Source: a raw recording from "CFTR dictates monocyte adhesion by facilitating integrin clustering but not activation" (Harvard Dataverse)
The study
The authors ask how CFTR, the chloride channel mutated in cystic fibrosis, affects monocyte adhesion and the integrins involved. Flow-chamber recordings were made on three experiment days, with or without the chemokine CCL2 and with 0, 10 or 50 µM CFTR inhibitor.

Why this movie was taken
It is one of many short fields collected to compare adhesion between conditions. Here there is no CCL2 (inferred from the folder label) and 50 µM CFTR inhibitor (compound and timing not recorded). The monocytes' source is not recorded; other folders use human blood monocytes. The paper describes a chamber coated with P-selectin and ICAM-1. Single panel, transmitted light with DIC-like relief; nothing is fluorescently labelled, so integrins cannot be seen. The dark band at an edge appears to be the channel wall. Flow runs right to left (inferred); shear stress and time since flow began are unknown. 30 raw frames, 0.1 s apart (inferred rate), 0 to 2.9 s; about 0.97 µm per pixel (inferred), field about 500 µm wide. No registration or shading correction. 'Adherence' names the assay, not what each cell does. The field was not chosen for its content and may be uneventful.

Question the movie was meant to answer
How do monocytes in this condition behave on the coated surface under flow, and which, if any, stay in place?

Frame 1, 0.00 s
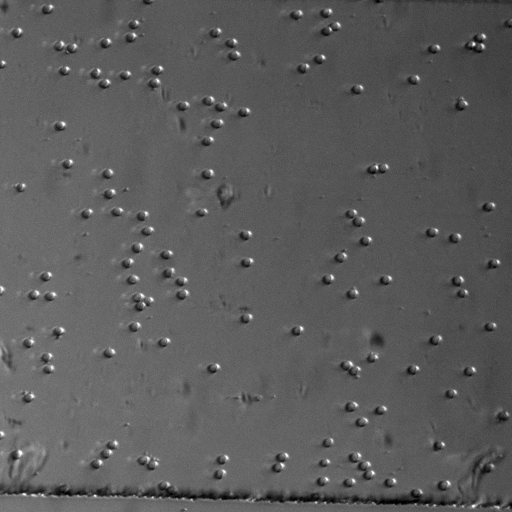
Monocytes are meeting a simplified inflamed vessel wall: a chamber floor described as coated with P-selectin and ICAM-1. In other work, P-selectin binds PSGL-1 on the monocyte through fast-forming, fast-breaking bonds that slow the cell and let it roll. Firm arrest follows when integrins such as LFA-1 and Mac-1 extend, gain affinity and grip ICAM-1, usually prompted by a chemokine. CCL2 is absent here, so arrest would have to rely on basal integrin activity, selectin signalling or an effect of blocking CFTR. How chloride transport might reach the integrins cannot be read from unlabelled cells.

Roughly a hundred monocytes already lie near the focal plane of the floor, so they have settled or been captured before recording began. Nearly all are compact and round, about 10 to 12 µm across, without the flattened, polarised outline of spreading or crawling cells. A few carry small bumps, possibly blebs or attached platelets. Many sit singly, others in pairs or short strings, which could reflect capture by neighbours, clumping or chance. Roundness fits rolling, early arrest or simple settling alike, and one frame cannot separate them. The test is which cells hold their place against the flow over the next three seconds.

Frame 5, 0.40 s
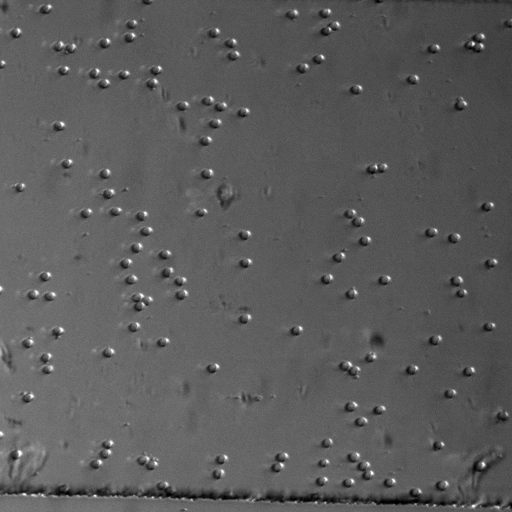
Most monocytes are probably rolling: they creep right to left, the inferred flow direction, while marks on the chamber floor stay put. A typical cell advances just under 1 µm in 0.4 s, about 2 µm/s. A cell carried freely beside the floor would usually move much faster at the shear used in such assays, so bonds to the surface are probably holding these back, although the shear here is unknown. P-selectin bonds breaking at the rear as new ones form ahead would produce this slow advance.

Speeds differ between neighbours. One monocyte by the debris near the wall jumps 8 to 9 µm, nearly all within the first 0.2 s (about 40 µm/s), and slows as it comes up against that debris, so recapture by floor bonds and simple obstruction are both possible. One cell in a short string near the wall and another near the opposite edge each cover about 4 µm (around 11 µm/s), the latter still speeding up. In neutrophils rolling on P-selectin, the break of a single load-bearing tether throws the cell forward in a small jump (PMC4928115), and similar losses probably act here. About one cell in eight shifts less than 0.5 µm, but 0.4 s cannot tell arrest from a pause. All remain round, with no visible spreading.

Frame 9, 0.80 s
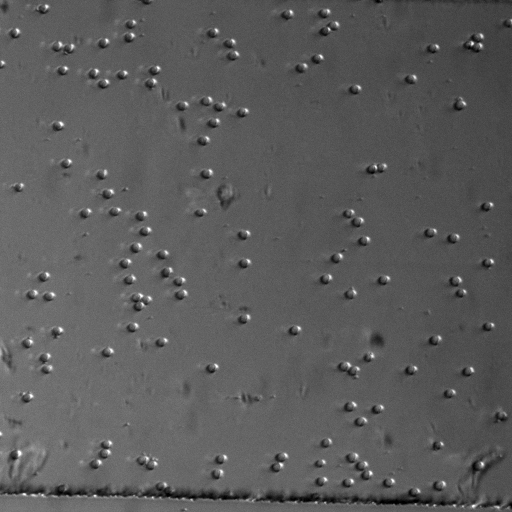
The monocytes keep up slow, probably bond-limited rolling: a typical cell again advances just under 1 µm in 0.4 s, about 2 µm/s, with no sign of the population stopping or letting go. Individual cells do change pace. The fast cell near the wall debris now creeps about 1 µm, and the fast cell in the short string near the wall has also slowed to about 1 µm. The fast cell near the opposite edge covers about 4.5 µm, but over 3 µm of that comes in a single 0.1 s jump (about 35 µm/s), after which it drops to the common creep. A single cell near the wall makes a similar short dash of about 3 µm. Jump followed by creep fits the sudden loss of one or a few load-bearing P-selectin–PSGL-1 attachments and the formation of new ones, though local gaps in the coating would do the same.

One faster cell near the upstream edge, which moves about 3 µm, seems to bring a small bump into view at its edge, which would fit rotation; typical cells would turn only about 10°, too little to see.

Almost a fifth of the cells, including one of a touching pair, shift by less than 0.5 µm. So many brief slowdowns suggest pauses within rolling rather than arrest, and none spreads.

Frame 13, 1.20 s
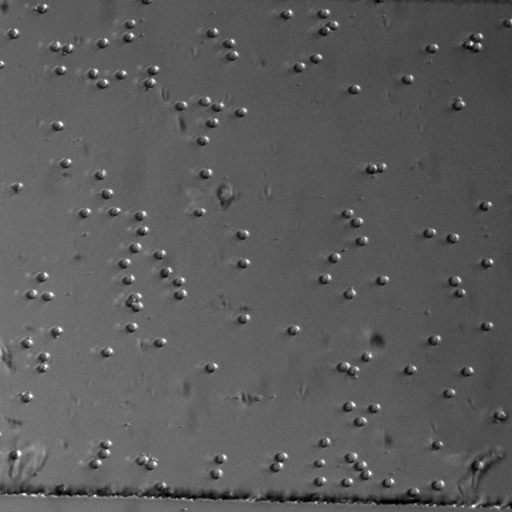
One monocyte in a cluster of three breaks away from steady creeping. It starts upstream of its two touching neighbours, blurs and overlaps the upper one, then ends against their downstream side. It covers roughly 15 µm, mostly within 0.3 s, or about 50 µm/s on average and faster at the start. Its floor bonds probably failed, letting flow tip it over its neighbours; the overlap and change of focus fit climbing better than slipping around. Still being in contact suggests the neighbours are retaining it: in other leukocytes, L-selectin on one cell can bind PSGL-1 on another. Simple obstruction is also possible.

The two neighbours are jolted about 1.5 µm downstream as the cell passes, several times their usual pace, then return to creeping. The collision therefore passes force to them, yet their own attachments withstand it. Elsewhere, most monocytes still advance a little under 1 µm per 0.4 s. The downstream-shifting member of a close pair covers about 4 µm, mainly in the latter half, consistent with a brief loss of bonds. Many cells barely move in so short a time, but none spreads, so firm arrest remains unproven.

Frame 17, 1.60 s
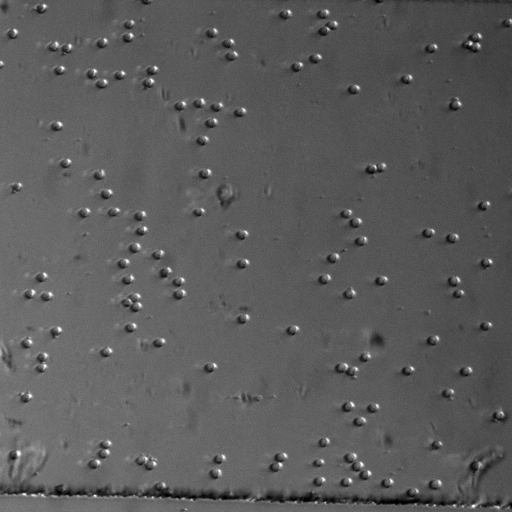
Most monocytes keep rolling slowly, just under 1 µm in this interval, but a few slip further. One cell in a small group upstream of the gap between neighbours pulls away from its neighbour and covers about 5 µm, near 13 µm/s, drifting slightly sideways. It advances over several frames rather than in a single jump and has slowed again by the end, so it has probably lost many of its bonds while still being held back by a few, or by drag close to the floor.

In the cluster of three, the monocyte that has just climbed past its neighbours advances only about 3 µm more, settling against their downstream side while apparently still touching both. It has come down from a burst to little more than a fast creep, which fits brief release followed by retention, though whether floor bonds or the neighbours slow it is unclear.

A knobbly cell and one in a string by the wall each cover about 3 µm. By contrast, about one cell in six stays within 0.5 µm. The downstream cell of the touching pair does not measurably advance in this interval, which makes it the strongest arrest candidate so far. It remains round, so even if it is held by integrins, spreading has not begun.

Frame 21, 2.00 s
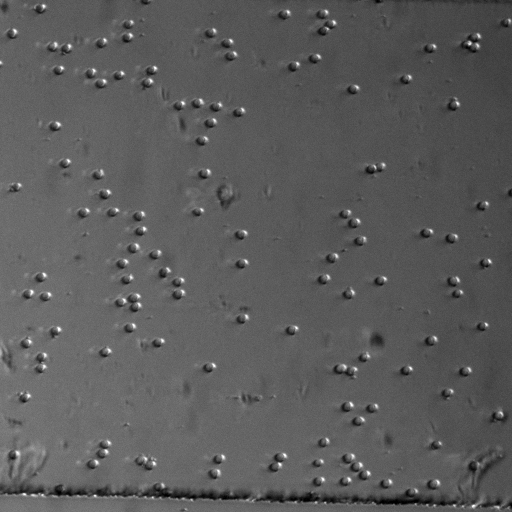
Most monocytes keep rolling slowly, again just under 1 µm per 0.4 s. The clearest change is in the three-cell cluster, where the monocyte that passed its two neighbours now moves off their downstream side. It covers roughly 6 µm, mostly in a blurred step between 1.7 and 1.9 s (over 20 µm/s), then almost matches the neighbours' creep. It probably rolled off them and regained floor bonds; with at most edge contact left, retention by the neighbours is a weaker explanation here, though flow shielding remains possible.

A few single cells cover about 3 µm, probably holding fewer bonds than average. At the upstream edge one cell is just entering view, so cells arrive already near the floor, but its speed cannot yet be measured.

The downstream member of the touching pair and about a sixth of the other cells hold within 0.5 µm. The pair cell has nevertheless drifted nearly 2 µm since the start, about 1 µm/s, so very slow rolling now explains it better than arrest. It is still round, so any integrin grip has produced no visible spreading.

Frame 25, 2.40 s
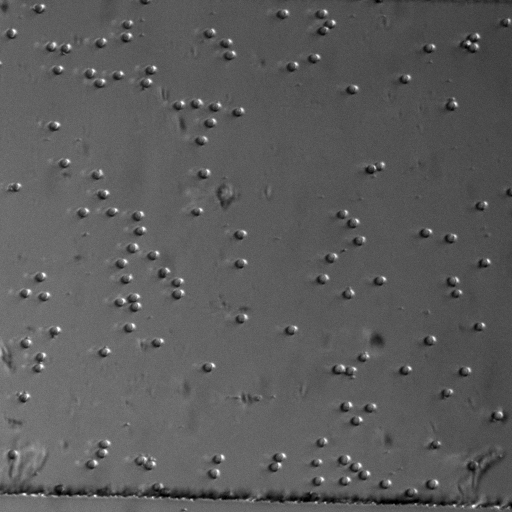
The monocytes stay in slow, probably selectin-limited rolling, and this interval passes without the abrupt releases seen earlier. A typical cell advances a little under 1 µm, so bond loss and replacement under most cells appear roughly balanced. Small slips persist: one cell in the clustered string near the wall covers about 4 µm, and a few others, including the leading cell of a midfield group and a single cell near the upstream edge, cover about 3 µm, probably on fewer bonds.

The newcomer at the upstream edge advances only about 2 µm. It has therefore entered already slowed near the floor, although it is partly cut off by the field edge.

The downstream member of the touching pair again moves less than 0.5 µm while its partner starts to swing around it, still in contact. Over 2.4 s, however, it has crept about 2 µm without a lasting stop. A steady crawl at under half the common pace fits rolling on more or longer-lived bonds. Local integrin activation beside engaged PSGL-1 can occur within a second in neutrophils on P-selectin (PMC9692129), so integrin help with this slowing is possible, but it is only a guess here. Both cells remain round.

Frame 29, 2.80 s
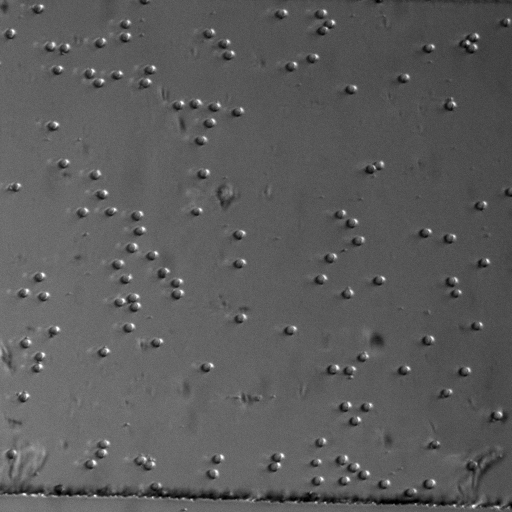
The monocytes end this interval much as they began: still attached, most creeping just under 1 µm and none convincingly stopped. Local slips continue. Near the out-of-focus dark spot, the leading cell of a closely spaced pair draws away from its partner, covering about 5 µm (roughly 13 µm/s) while the partner moves only about 1 µm. It advances gradually over all the frames, so it is probably rolling on fewer bonds rather than being released, and any adhesion between the two is too weak to hold it. In the triad nearby, the upstream cell closes about 3.5 µm on its neighbours. In the loose midfield group, one round cell accelerates over the last 0.2 to 0.3 s and also covers about 3.5 µm.

About a fifth of the cells move less than 0.5 µm here, but even the slowest tracked cells have advanced 2.5 to 3 µm since the start, and all remain round. Over nearly three seconds, slow, probably selectin-supported rolling therefore dominates, with pauses rather than demonstrated arrest. Whether CFTR inhibition shapes that balance needs matched untreated fields and longer tracking.

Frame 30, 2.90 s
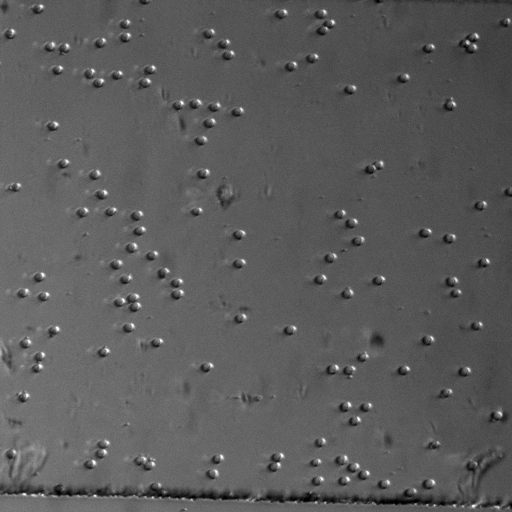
The monocytes remain attached in this last 0.1 s, with no new capture or spreading visible. At the usual creep of about 2 µm/s, a rolling cell would advance only about 0.2 µm, less than one raw pixel, so most look unchanged and this interval alone cannot separate rolling from arrest. The round cell in the loose midfield group that was already speeding up slips another 1.7 µm downstream (about 17 µm/s), probably on fewer bonds. Its steady acceleration over the preceding frames makes this slip more convincing than a single small step would be.

The touching pair stays together, and its downstream cell keeps its round shape, but it has moved between 2 and 3 µm since the start. Across the recording, the monocytes therefore mostly roll slowly, probably on P-selectin bonds, with occasional slips and short pauses, and no tracked cell holds its place throughout. Basal integrin binding to ICAM-1 might contribute to the slowest cells, but slower selectin-supported rolling explains them equally well. This field alone cannot show what CFTR inhibition changes.

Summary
Monocytes captured before 0 s mostly roll slowly over a floor described as coated with P-selectin and ICAM-1. Typical cells advance about 6 to 7 µm by 2.9 s, roughly 2 µm/s, while floor marks stay fixed. P-selectin–PSGL-1 bonds breaking behind and forming ahead, known from other work, probably set this pace. The steady creep is broken by short slips of 3 to 9 µm in individual cells, some lasting only 0.1 to 0.2 s, much like the jumps of neutrophils when a load-bearing tether breaks (PMC4928115). The largest event is in one triad: between 0.9 and 1.2 s the upstream cell passes over its neighbours at about 50 µm/s and jolts them about 1.5 µm. It rests against their downstream side, then steps away at 1.7 to 1.9 s and slows to about 1 µm/s. Its burst suggests that flow can push a poorly held cell far faster than the common creep, so bonds, not merely weak flow, probably slow the rest. From about 1.8 s one newcomer enters, already slow. No cell visibly spreads; integrin engagement with ICAM-1, or any CFTR effect on it, is invisible here.

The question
Largely answered for this field. Nearly all monocytes remain near the floor and creep downstream. About 120 could be followed, and none stays put: even the slowest, the downstream cell of the midfield touching pair, drifts 2 to 3 µm in 2.9 s. In any 0.4 s window, 12 to 21% of cells move less than 0.5 µm, but these are mostly different cells pausing. Firm arrest is therefore not seen, and none spreads. By contrast, a same-day field with CCL2 and the same inhibitor dose contains cells fixed in place for the whole recording, one of them spread. A same-day field with neither CCL2 nor inhibitor creeps at a similar median of about 2 µm/s. Single short fields with unknown shear cannot establish CFTR dependence or integrin use.

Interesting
1. The triad's upstream cell overtakes its neighbours, then slows (0.9 to 2.0 s). Lost floor bonds followed by recapture is probable; a role for cell-to-cell L-selectin–PSGL-1 contacts is speculative. Blocking either molecule while imaging at high speed would test this.

2. In the touching pair, the upstream monocyte shifts about 3 µm sideways around its slower partner while staying in contact, mostly after 1.6 s. The movement is fairly certain; adhesion rather than obstruction is uncertain. Blocking L-selectin or PSGL-1, or comparing pairs at several shear rates, could separate them.

3. Small bumps swing to the leading side of two cells, one near the downstream edge (1.2 to 2.4 s) and one farther upstream (1.6 to 2.9 s). Each bump advances roughly 8 to 9 µm over those times or slightly longer while its cell moves only about 2 µm. Rolling without slip would carry a surface feature at most about twice as far as the cell, so a platelet or other particle shifting around the cell, or spinning with slip, fits better than simple rolling. A flank bump on another upstream cell stays in place over 11 µm of travel, as expected near a rolling axis. Confidence is low; surface-bound beads and platelet staining would decide.

